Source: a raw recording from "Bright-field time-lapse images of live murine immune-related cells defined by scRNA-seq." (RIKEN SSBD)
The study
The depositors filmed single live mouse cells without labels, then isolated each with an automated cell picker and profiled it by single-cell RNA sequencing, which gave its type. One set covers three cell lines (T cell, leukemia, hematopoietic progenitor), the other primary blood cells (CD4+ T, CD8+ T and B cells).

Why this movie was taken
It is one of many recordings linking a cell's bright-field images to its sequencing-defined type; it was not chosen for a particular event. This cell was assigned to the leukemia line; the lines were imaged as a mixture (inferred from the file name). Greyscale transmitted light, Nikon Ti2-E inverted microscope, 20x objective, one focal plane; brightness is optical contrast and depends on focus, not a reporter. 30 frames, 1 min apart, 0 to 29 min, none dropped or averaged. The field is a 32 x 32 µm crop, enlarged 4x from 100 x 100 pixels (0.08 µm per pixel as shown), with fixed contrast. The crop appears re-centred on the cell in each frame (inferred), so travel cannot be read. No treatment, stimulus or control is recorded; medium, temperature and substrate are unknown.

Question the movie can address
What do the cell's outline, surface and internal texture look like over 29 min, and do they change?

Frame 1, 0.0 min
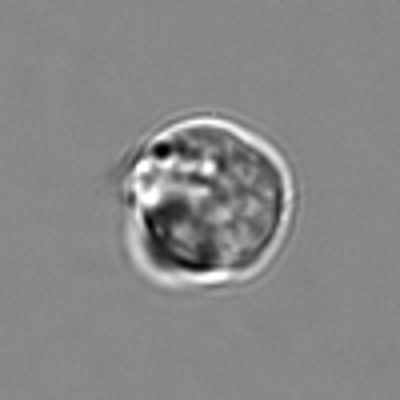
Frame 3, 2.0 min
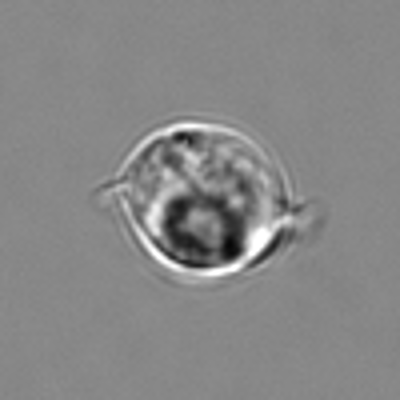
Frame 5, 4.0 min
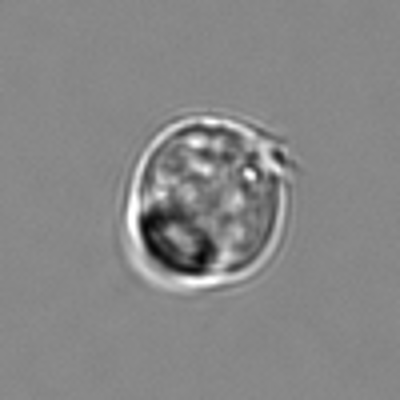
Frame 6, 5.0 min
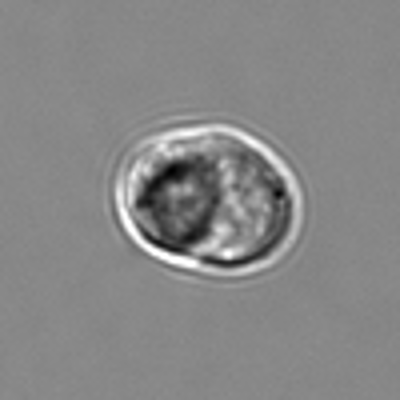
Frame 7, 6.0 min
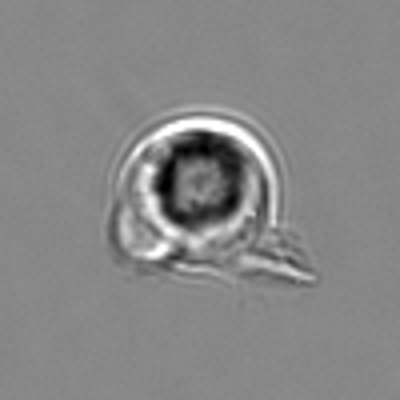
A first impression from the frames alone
The persistent 'lobe' could be a separate body carried by the cell, not part of it. Seen: a smooth, dark body keeps a diameter of about 6-7 µm while the rest of the cell changes shape completely. At 14-15 min the cell's sharp edge crosses it. At 28-29 min a sharp line again runs across its base, and at 3 min the cell curves around it like a cup. Granules are never clearly seen entering it. Inference: an attached small cell, apoptotic body or partly enwrapped particle would explain the constant size, distinct contrast and recurring boundary, and the notes do not weigh this. Against it: at 13 min the outlines merge, at 17 min granular cytoplasm runs to a nearly cylindrical neck, and at 24 min one flank is continuous. It matters because picking both bodies would put two sources of RNA into one profile.

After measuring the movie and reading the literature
Dark lobe, probably the cell's own, not proven
In one filmed leukemia cell a dark, smooth body about 6-7 µm wide persists for all 29 minutes; it looks more like a lobe of the cell than a second body stuck to it, but this label-free, single-plane movie cannot decide, and a measurement meant to test the join proved unable to do so.

The decisive test, whether membrane and cytoplasm are continuous between body and cell, cannot be run on a label-free, single-plane movie. My image substitute, the intensity step between body and cell, failed its control: it missed all 5 frames in which a line is plainly visible (15, 16, 28-30). Its low scores in 10 of 16 frames therefore do not show an open neck.

What is seen: one leukemia-line cell carries a dark rounded body in 30 of 30 frames. Circle fits average about 7.0 µm early and 6.3 µm in profile, range 5.3-7.8 µm. It is not of fixed shape; it becomes cylindrical, pointed, kidney-shaped and dome-like. That excludes a rigid bead but not a soft neighbour.

Three observations favour a lobe of the same cell. The outlines merge into one contour at 13 min and no wall is visible at 17 min. One flank is continuous at 24 and 25 min, 2 of 16 lobe frames. In plate2_7 a smaller dark knob sits at one end for most of 18 frames, flattens into the outline and is gone at frame 19, and in plate11_87 a smooth finger disappears within a minute.

Against this, crossing lines appear in 5 frames, the boundary is strong at 16 and 23 min, 11 of 16 frames have a notch on both flanks, no granule is clearly seen entering, and 0 of 5 other movies has a body so large and lasting.

Projection could have produced much of the first reader's evidence. The body's halo is broader than the cell's sharp edge at 14-15 min, so overlap at different heights could give the crossing lines, and defocus the 'cup' at 3 min. Projection could equally hide a real contact. Frames were not averaged or dropped, but the 32 µm crop and 29-min excerpt hide any earlier joining or later separation, and 4x enlargement adds no detail.

The record does not mention the body and no paper was found. The nearest work opened is on stable-bleb cells (PMC4328143); uropods are described in human leukemia cells (PMC9763939, PMC7010256). What remains is one unlabelled example. I put a lobe of the same cell at 66% and a separate attached body at 25%, a lean rather than a finding. Mechanism, identity as uropod or bleb, and mixed RNA are untested. The picked cell's transcriptome could be checked for a doublet signature; repeats would need bleaching of a cytoplasmic dye across the neck, a DNA dye and z-stacks.

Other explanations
1. Separate attached body (small cell, cell fragment, apoptotic body), about 0.25. For: persistence, distinct contrast, crossing lines in 5 frames, strong boundaries at 17 and 24, notches on both flanks in 11 of 16 frames, nothing this large in 5 other movies. Against: merged contour at frame 14, no visible wall at 18, continuous flank at 25-26. A soft adhering body could also deform, so deformation excludes only a rigid bead. No joining or separation is seen in 29 min.
2. Body partly engulfed by or inside the cell, about 0.05. For: cup-like look at frame 4. Against: position inside is not established in projection and no vacuole rim is resolved.
3. Nucleus-filled lobe or unequal/late cytokinesis, about 0.03. No DNA label; no furrow progression seen; not testable.
4. Purely optical artefact, about 0.01. It protrudes in profile for about 14 min.

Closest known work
Nearest opened: PMC4328143 (passages read). Zebrafish progenitors adopt a stable pear shape with a large spherical protrusion at the front ('stable-bleb' cells), non-motile on adhesive 2D substrates. Same: a persistent rounded protrusion on one cell. Differs: species, serum or contractility induction, labelled cortex, front known. Left as new: only one unlabelled example in a mouse leukemia line, of unproven continuity.
PMC9763939 (passages read): human B-leukemia line MEC-1 has pronounced uropods in confinement; uropod marked by vesicles, no dark sphere described in the passages.
PMC7010256 (passages read): human CLL cells polarise with a CD50-rich uropod; antibody-defined.
PMC8534218 (passages read): review of cell-in-cell structures, for the engulfment rival; in entosis the inner cell lies in a giant vacuole, not resolved here.
PMC10516525 (not opened; abstract opening): doublets of interacting cells in scRNA-seq, the general form of the picking concern.

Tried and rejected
Boundary-step score: rejected as evidence for an open neck. It misses 5 of 5 lines visible by eye, and on seven frames of smaller comparison lobes it gives 0.87, 0.11, -0.26, -0.32, -0.48 and two undefined, with poor fits on several. My first submission leaned on it and also said the plate2_7 lobe came and went within minutes; a check shows it persists in most of frames 1-18. Both are corrected.
Projected area: about 150 µm² before to about 220 µm² with the lobe in profile, and halo diameters of 10.1-13.0 µm in near-round frames; height unknown, so volume conservation cannot be judged either way.
Smoothness: confounded by defocus and reversed at frames 26-28. Automatic neck width jumps between 2.2 and 7.6 µm, not used. Flank cusp brightness clipped. Darkness: -61 in the main movie, -51 in plate2_7 and -17 to -41 in the other four, so not distinctive against plate2_7.

